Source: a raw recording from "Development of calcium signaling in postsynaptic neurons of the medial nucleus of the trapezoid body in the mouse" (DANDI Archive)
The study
The MNTB is an auditory brainstem relay of glycinergic neurons, each driven by a giant glutamatergic synapse, the calyx of Held. The authors image calcium in slices from mice aged one day to three weeks, spanning hearing onset (about day 12), while giving receptor agonists or trains of electrical stimuli.

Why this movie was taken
It is one of many raw recordings, made to compare calcium signalling across ages and stimuli; it was not picked for what it shows. Slice from a male mouse, postnatal day 7, with 50 Hz electrical stimulation; stimulus times and electrode position are not recorded. Widefield GCaMP fluorescence, brighter as calcium rises; which cells express it is not stated. Left: fluorescence at fixed contrast, not bleach-corrected. Right: dF/F against each pixel's running 40 s median, detrended and smoothed; dark grey is no change, black -7.5%, white +22.4%. A running baseline hides slow or sustained changes. Paired light and dark edges suggest movement, bands or uniform shifts may be optical; motion is not corrected. Every second frame of raw frames 31-223 of 240, about 2 s apart, 0 to 192.2 s, pixels binned 4x4; stimuli may fall outside the excerpt. Scale not recorded; view may be rotated or mirrored.

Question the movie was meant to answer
Does calcium in MNTB neurons at this age change with 50 Hz stimulation, and if so when and in which cells?

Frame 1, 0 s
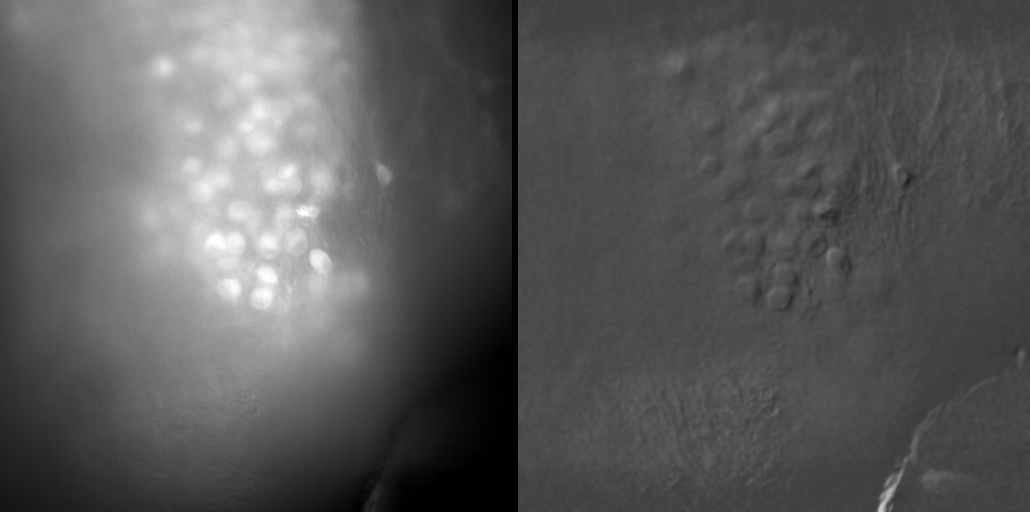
The MNTB's principal neurons sit at rest or at a steady calcium level here, with no convincing calcium transient yet. Several dozen rounded GCaMP-bright cell bodies, probably principal neurons, are packed into an elongated cluster, with faint fibre-like strands beside it and a lone bright cell farther out.

From other work, each principal neuron is driven mainly by one calyx of Held, which already forms a large somatic synapse by postnatal day 7, before hearing begins. Glutamate from the calyx depolarizes the neuron, and calcium enters through voltage-gated channels and, at this age, NMDA receptors and calcium-permeable AMPA receptors, before buffers, pumps and exchangers clear it. A 50 Hz train tests whether repeated input loads calcium faster than the soma can clear it. At this sampling rate, a response would appear as a summed rise across the soma, not as separate spikes.

In dF/F, most somata carry paired light and dark rims, as do the fibres, and the brightest streak follows the tissue edge; slight slice movement explains this better than calcium entry. Raw brightness differs between cells, but GCaMP expression and depth could cause this as readily as resting calcium. Whether stimulation has already begun is unknown.

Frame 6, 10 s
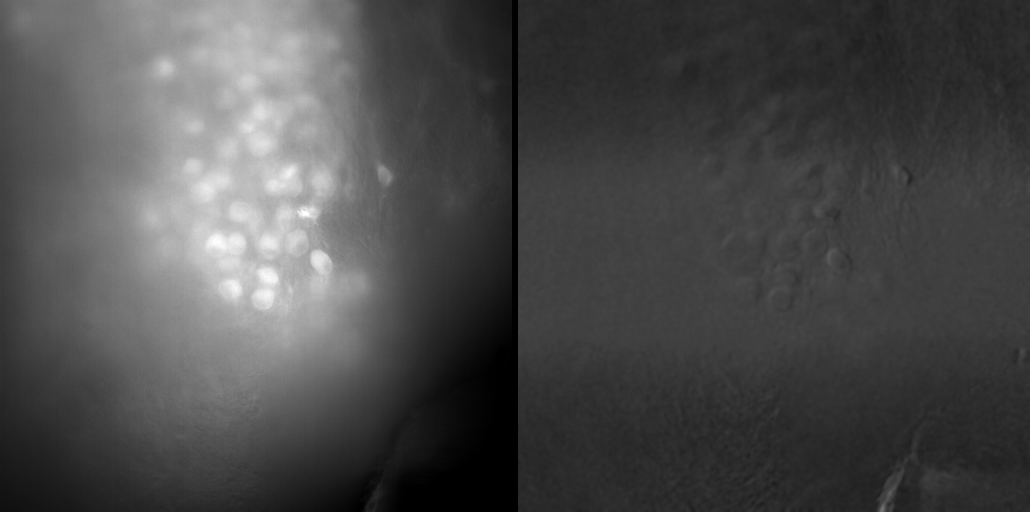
The principal neurons still show no calcium transient: over these 10 s no soma fills in evenly with brighter GCaMP signal and then decays, in the cluster or in the lone cell beside the fibres. A train that summed calcium in the soma should raise signal across whole cell bodies, in the subset whose calyces were recruited. Instead, the somata, fibres and tissue edge keep their paired rims, which fade together at 10 s as the cells shift very slightly. That supports the earlier reading of slice movement. The dimming at 10 s is not calcium clearance, because it crosses cells and cell-free tissue alike in broad bands, as an illumination or readout change would.

The quiet could mean that no train has been delivered yet, that the electrode is not recruiting these axons, or that the calcium entering is too small to detect. A steady plateau would also be hidden by the running baseline, so this is not yet evidence that the synapses fail to respond.

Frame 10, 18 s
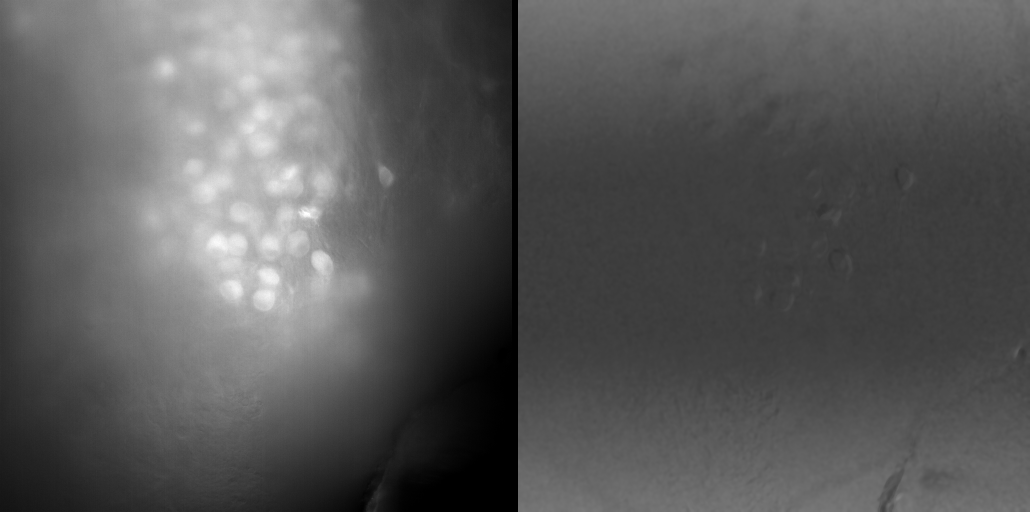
The principal neurons remain without a detectable calcium transient through 18 s. No soma in the cluster, nor the lone cell beside the fibres, brightens evenly and then decays as summed entry from a 50 Hz train should make it do. The rims around the somata nearly vanish by 14 to 16 s, then return at 18 s with their light crescents on the opposite side of several cells. Calcium entering near the membrane could in principle favour one edge of a soma, but here the lone cell and the tissue edge change with the neurons. A small slice displacement through its median position therefore explains it better.

The brightening at 18 s is not a calcium wave or a recruited group of neurons: it spans neurons and cell-free tissue in straight bands, while the best-focused somata between them stay flat. So any response to stimulation in this interval was either absent or too small to separate from these optical changes.

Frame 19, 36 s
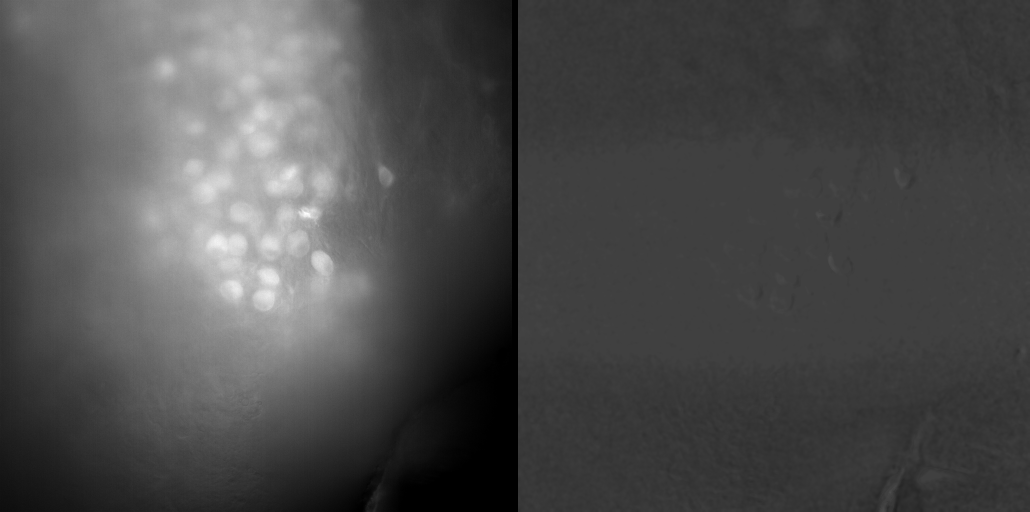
The principal neurons still hold their calcium without a detectable transient through 36 s; no soma brightens evenly and then decays. The fall in signal between 20 and 24 s is not recovery from a train, because the raised bands vanish from cell-free tissue as well as from the cluster, and the somata between them had never risen.

The rims around the somata are strongest at 24 s, then become faint, nearly complete rings in several cells at 28 s. A calyx wraps the soma, so presynaptic calcium could in principle draw such a ring if calyces express GCaMP. A small focus change is likelier, since the rings are gone by 30 s and one-sided crescents return by 32 to 36 s.

Silence without stimulation would not be surprising. In vivo before hearing onset, bursts starting in the cochlea drive this pathway, and a slice has lost that input. These neurons probably depend on the electrode for synchronous drive, and nothing here shows that it has recruited them.

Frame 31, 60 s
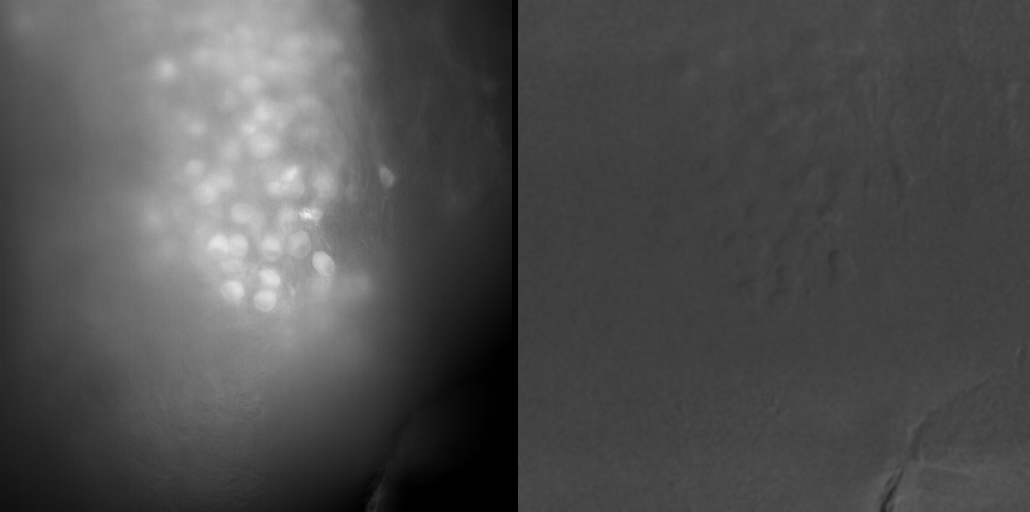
The principal neurons remain without a detectable calcium transient through 60 s; no soma in the cluster brightens evenly and then decays, and neither does the lone cell beside the fibres. The changes between 48 and 58 s are not recruited neurons. They flicker from sample to sample, up at 48 s, down at 50 s, up again from 52 to 56 s and well below baseline at 58 s, always in two straight bands that cover cells and cell-free tissue and leave the well-focused somata between them flat. GCaMP signal in neurons could not fall and recover together with bare tissue in this way.

The crescents on the somata fade by 44 to 48 s and return by 60 s with dark edges where several had light ones at 36 s. The cells have shifted very slightly together, and the tissue edge changes too, so slow slice drift explains this better than calcium falling at one side of each soma.

A brief train could still have been missed: if pumps, exchangers and buffers cleared a small calcium load within about 2 s, its peak could fall between samples. A large, prolonged load should have lasted long enough to show.

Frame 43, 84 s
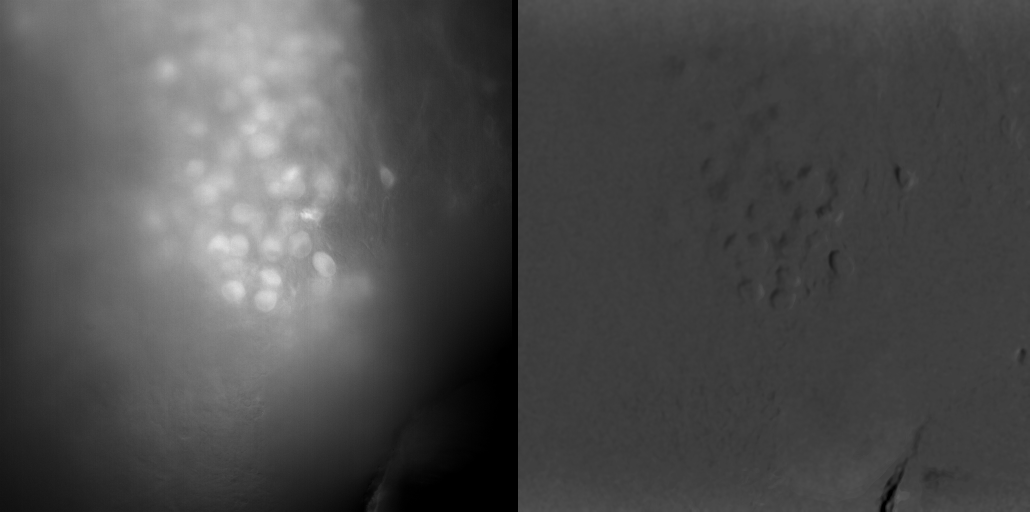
The principal neurons still show no detectable calcium transient through 84 s: no soma in the cluster fills in evenly and then decays, and the lone cell beside the fibres does not either. The dips at 64 and 72 s are not calcium clearance, because they cross neurons and cell-free tissue in the same straight bands.

The cells keep drifting together, by less than a tenth of a soma's width, and at 80 s they pass back through their recent median position. Light crescents seen on many somata at 68 to 76 s therefore nearly vanish at 80 s, then dark ones appear on the same side by 84 s, sharpest on the best-focused neurons and the lone cell. Inhibition or reduced calcium entry should dim a whole soma, and shrinkage should darken its entire rim. The one-sided dark edges, with fainter light edges opposite and a matching change at the tissue edge, instead indicate a small common displacement. Its cause is unknown, and with no soma-wide rise it is not evidence that a train was delivered.

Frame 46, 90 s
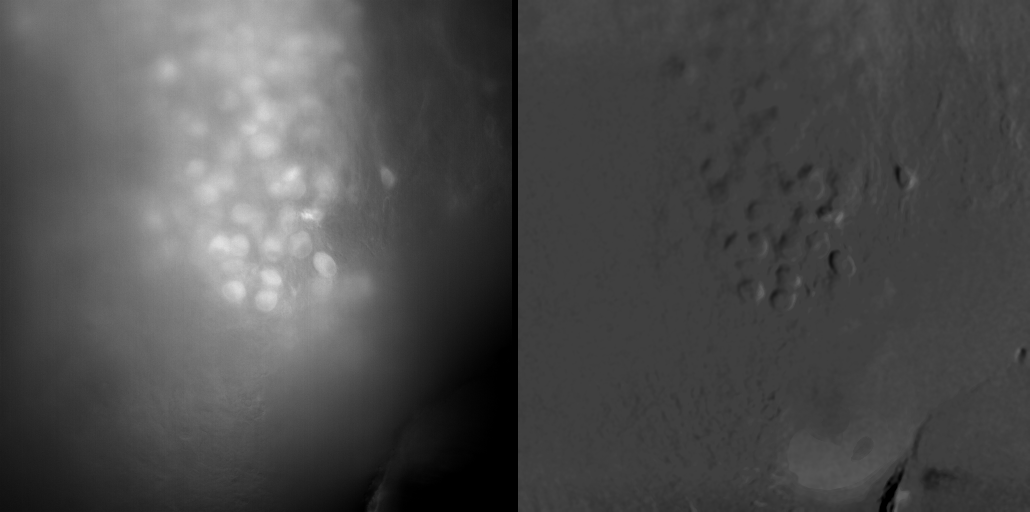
The principal neurons show no group calcium transient through 90 s, and the tissue beside the slit-like slice edge is not active either, although dF/F paints a light patch there by 90 s. The raw GCaMP signal in that patch stays within about half a percent of its level at 84 s, as does tissue elsewhere, so the patch is made by a shifting running baseline. Its sharp border and the darker oval inside fit that better than calcium in neuropil, axons or glia.

One blurred soma in the less-focused half behaves differently. Once the common drift is removed, it climbs by about 2% relative to its surroundings between about 76 and 90 s, slowly and without a sharp start. A single neuron gaining calcium at this pace, perhaps through spontaneous firing, is possible, although a cell so far out of focus could also brighten if the slice tilts slightly. No neighbours join it, so it is not a recruited group.

The opposed dark and light rims on the somata strengthen together, which shows that the slice is still drifting.

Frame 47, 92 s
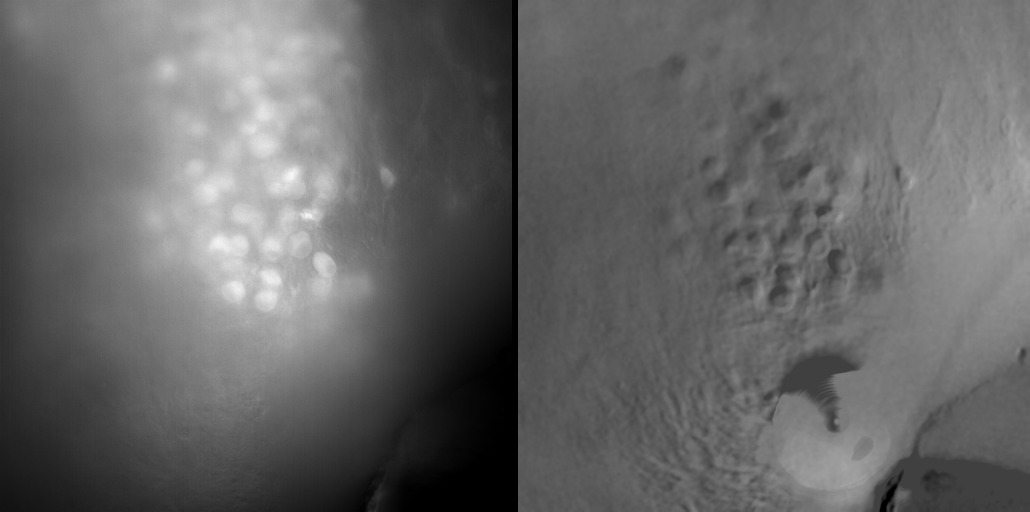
The MNTB's first group calcium response begins at 92 s, and the stimulus train has probably just been delivered. Fluorescence rises by about 6% across the cluster and up to 10% in the cell-poor tissue beyond the fibres, but only about 4% on the cluster's far side. Within this haze several round, soma-sized spots rise above their surroundings: cells bordering the fibres, a few deeper ones in the less-focused half, a dim deep cell at the end nearest the slice edge, and the lone cell. A lamp change could not pick out these cells, and the slice has moved too little since 90 s for movement to do so.

Two companion recordings, including one at 100 Hz from the same animal, brighten at this same sample, so the rise follows the protocol's clock. The early lead on the fibre side would fit axons being driven first and passing excitation to their target somata, although the electrode could also excite that tissue directly. The bright neurons look dark in dF/F mainly because haze is divided by their high baseline, and because of slight displacement; their calcium is not falling.

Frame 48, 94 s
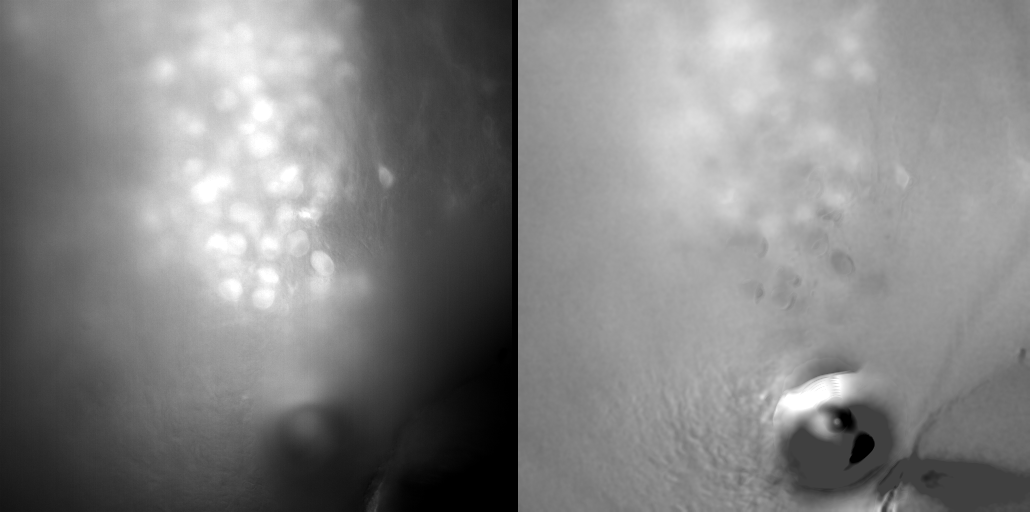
The MNTB response is much larger and wider at 94 s: GCaMP signal is up by about 15 to 17% across the cluster and 11 to 12% in cell-poor tissue. Many rounded somata, mostly in the less-focused half, fill in and rise above their own surroundings, as calyx-driven spikes summing calcium across whole cells should make them do. Two become the brightest cells in the less-focused half: one deep in it and one at its boundary with the best-focused half. The lone cell also rises as a whole. The best-focused somata change less in dF/F, partly because their baselines are bright; several still gain more signal than the tissue beside them, while others only follow it, so recruitment is uneven.

The haze probably sums out-of-focus somata, axons and neuropil. Glia could contribute if they express GCaMP.

A dark, round object with a paler centre appears near the slice edge, probably a gas bubble, and the slice shifts by about a tenth of a soma. The rise had begun at 92 s, before the object could be recognised, so the bubble is unlikely to have caused it. Both may follow the train; electrolysis at the electrode is a guess.

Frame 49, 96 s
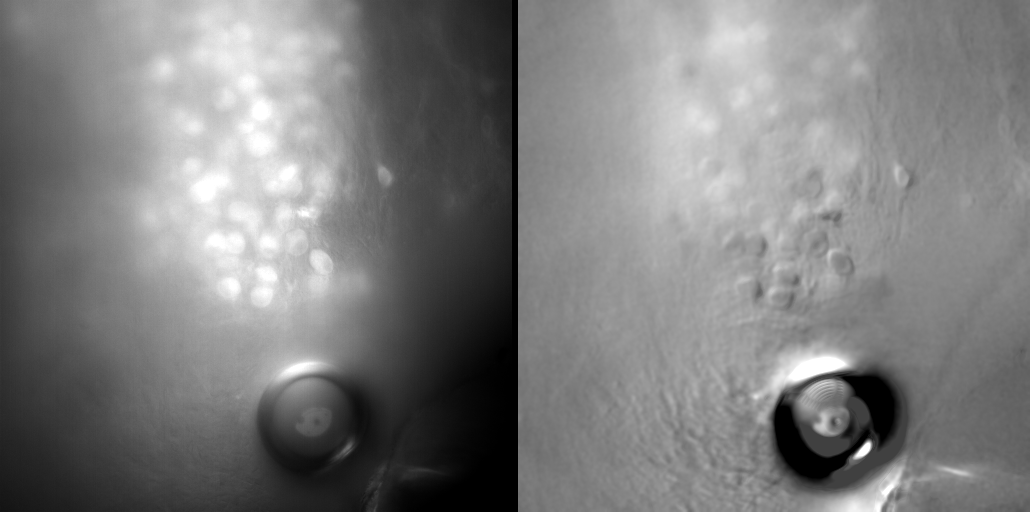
The principal neurons hold most of their calcium load at 96 s: the cluster is still up by about 14 to 16%, barely below 94 s, and the somata that filled in remain above their surroundings. A nearly flat top over two samples fits a train that was still running, or calcium extrusion that has only just begun to outpace entry. GCaMP's slow unbinding would also round off the peak. The two brightest responders stay at least as bright as before, and the lone cell keeps most of its whole-cell rise under the light and dark edge that movement adds.

The tissue beyond the fibres is already falling, from about 12 to 9%. If axons dominate there, they are clearing calcium sooner than the somata, as thin processes with a large membrane area could.

The object is now a sharp sphere with a dark rim and bright crescents, most likely a gas bubble. The slice has moved further by roughly a tenth of a soma, which puts new rims on the best-focused cells. Movement and lensing by the bubble limit what can be read in those cells, but they do not create the soma-shaped rises farther away.

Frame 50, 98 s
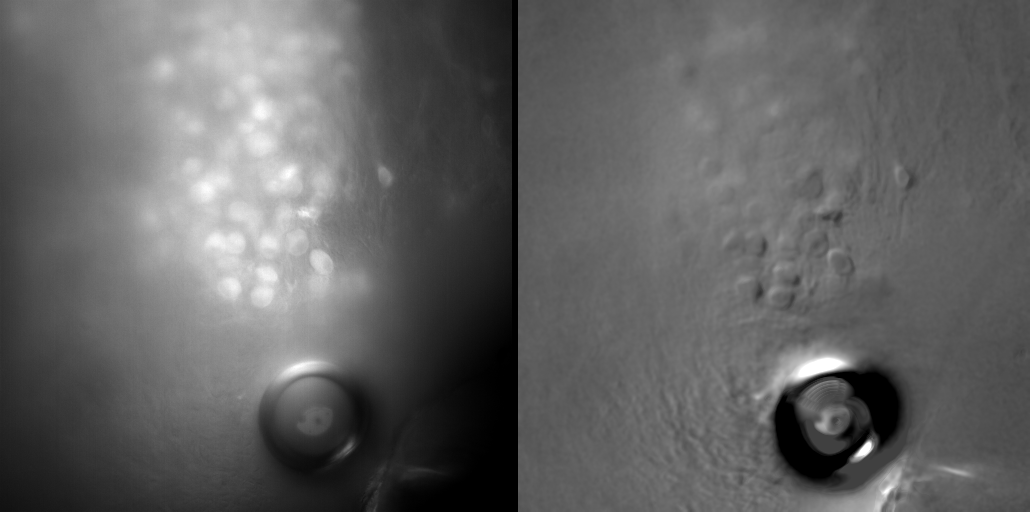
The MNTB is clearing its calcium load: between 96 and 98 s the rise across the cluster falls by about half, from about 15 to 7 or 8%, and most responding somata sink back toward their surroundings. The lone cell follows the same course. The bubble and the displaced slice barely change in these 2 s, so a focus shift cannot explain the fall. The time course fits pumps, exchangers and buffers working after entry has stopped, slowed further by GCaMP's own unbinding.

Two neurons do not follow the group. The boundary soma and the bright cell deep in the less-focused half both stay nearly 5% above the tissue around them, as even, rounded spots, although a running baseline hides most of this in dF/F. They may have taken in more calcium, or their entry may be continuing, for example if they keep firing. Which applies cannot be decided from one sample.

The best-focused somata mainly show movement rims, so their clearance is hard to separate from displacement.

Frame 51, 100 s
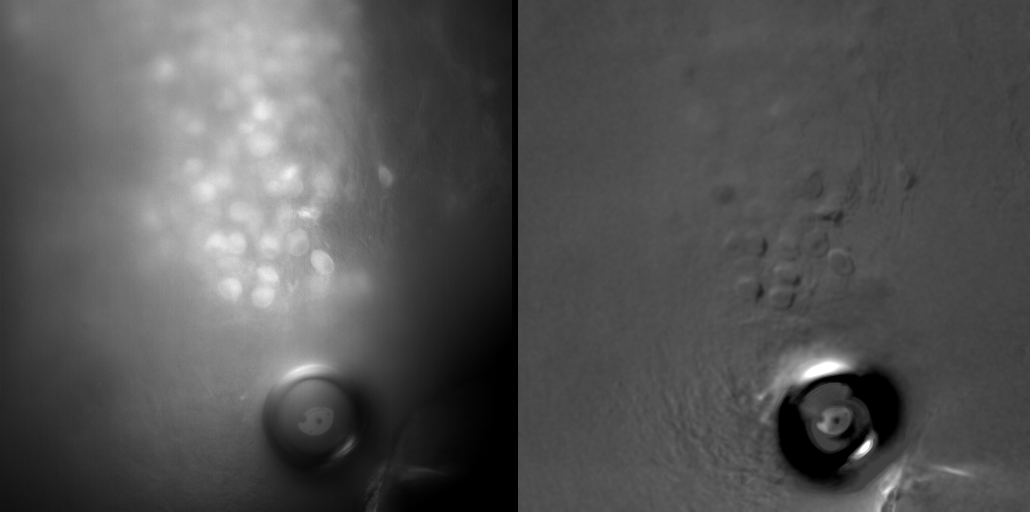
Most principal neurons have nearly completed their recovery by 100 s: the cluster is only 3 to 4% above its level before the rise, the lone cell is back at baseline, and tissue beyond the fibres has returned. The group response has therefore lasted roughly 8 s from first rise to near-complete decay, a plausible course for a summed calcium load sensed by GCaMP.

The two slow neurons are still elevated. The bright cell deep in the less-focused half holds at about 4% above its surroundings, with almost no decay since 98 s, and the boundary soma keeps about 3%. The boundary soma looks like an even dark disc in dF/F, but its raw fluorescence remains above its level at 90 s, so its calcium has not dropped below rest; the running baseline is sitting too high. Prolonged entry, release from internal stores or slower extrusion could each hold calcium up in single cells.

The best-focused somata keep their one-sided rims, so the slice is still displaced.

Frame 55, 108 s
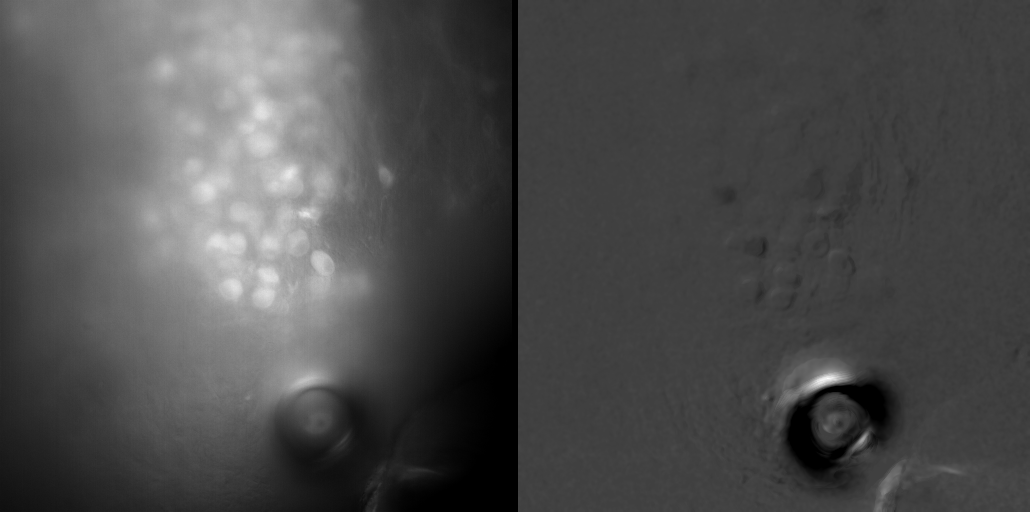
Most principal neurons are at or near their resting signal by 108 s, with no second group rise, but two cells carry on alone. The bright soma deep in the less-focused half still stands about 4% above its surroundings, far outlasting the group's decay. The boundary soma fell to about 2% by 104 s and has begun to climb again by 108 s. A second rise in one cell, while its neighbours stay quiet, suggests renewed calcium entry or release from stores; it could follow from continued firing after the train, but nothing here measures spikes.

The dark discs on the boundary soma and on a best-focused neuron near it are not falls in calcium. In raw fluorescence the first is above its level before the response and the second is unchanged since 100 s, so a baseline set too high makes them look dim. Damage would also be expected to lower their raw signal.

The bubble shrinks slightly or leaves focus, and the tissue ripples near it weaken as the slice relaxes.

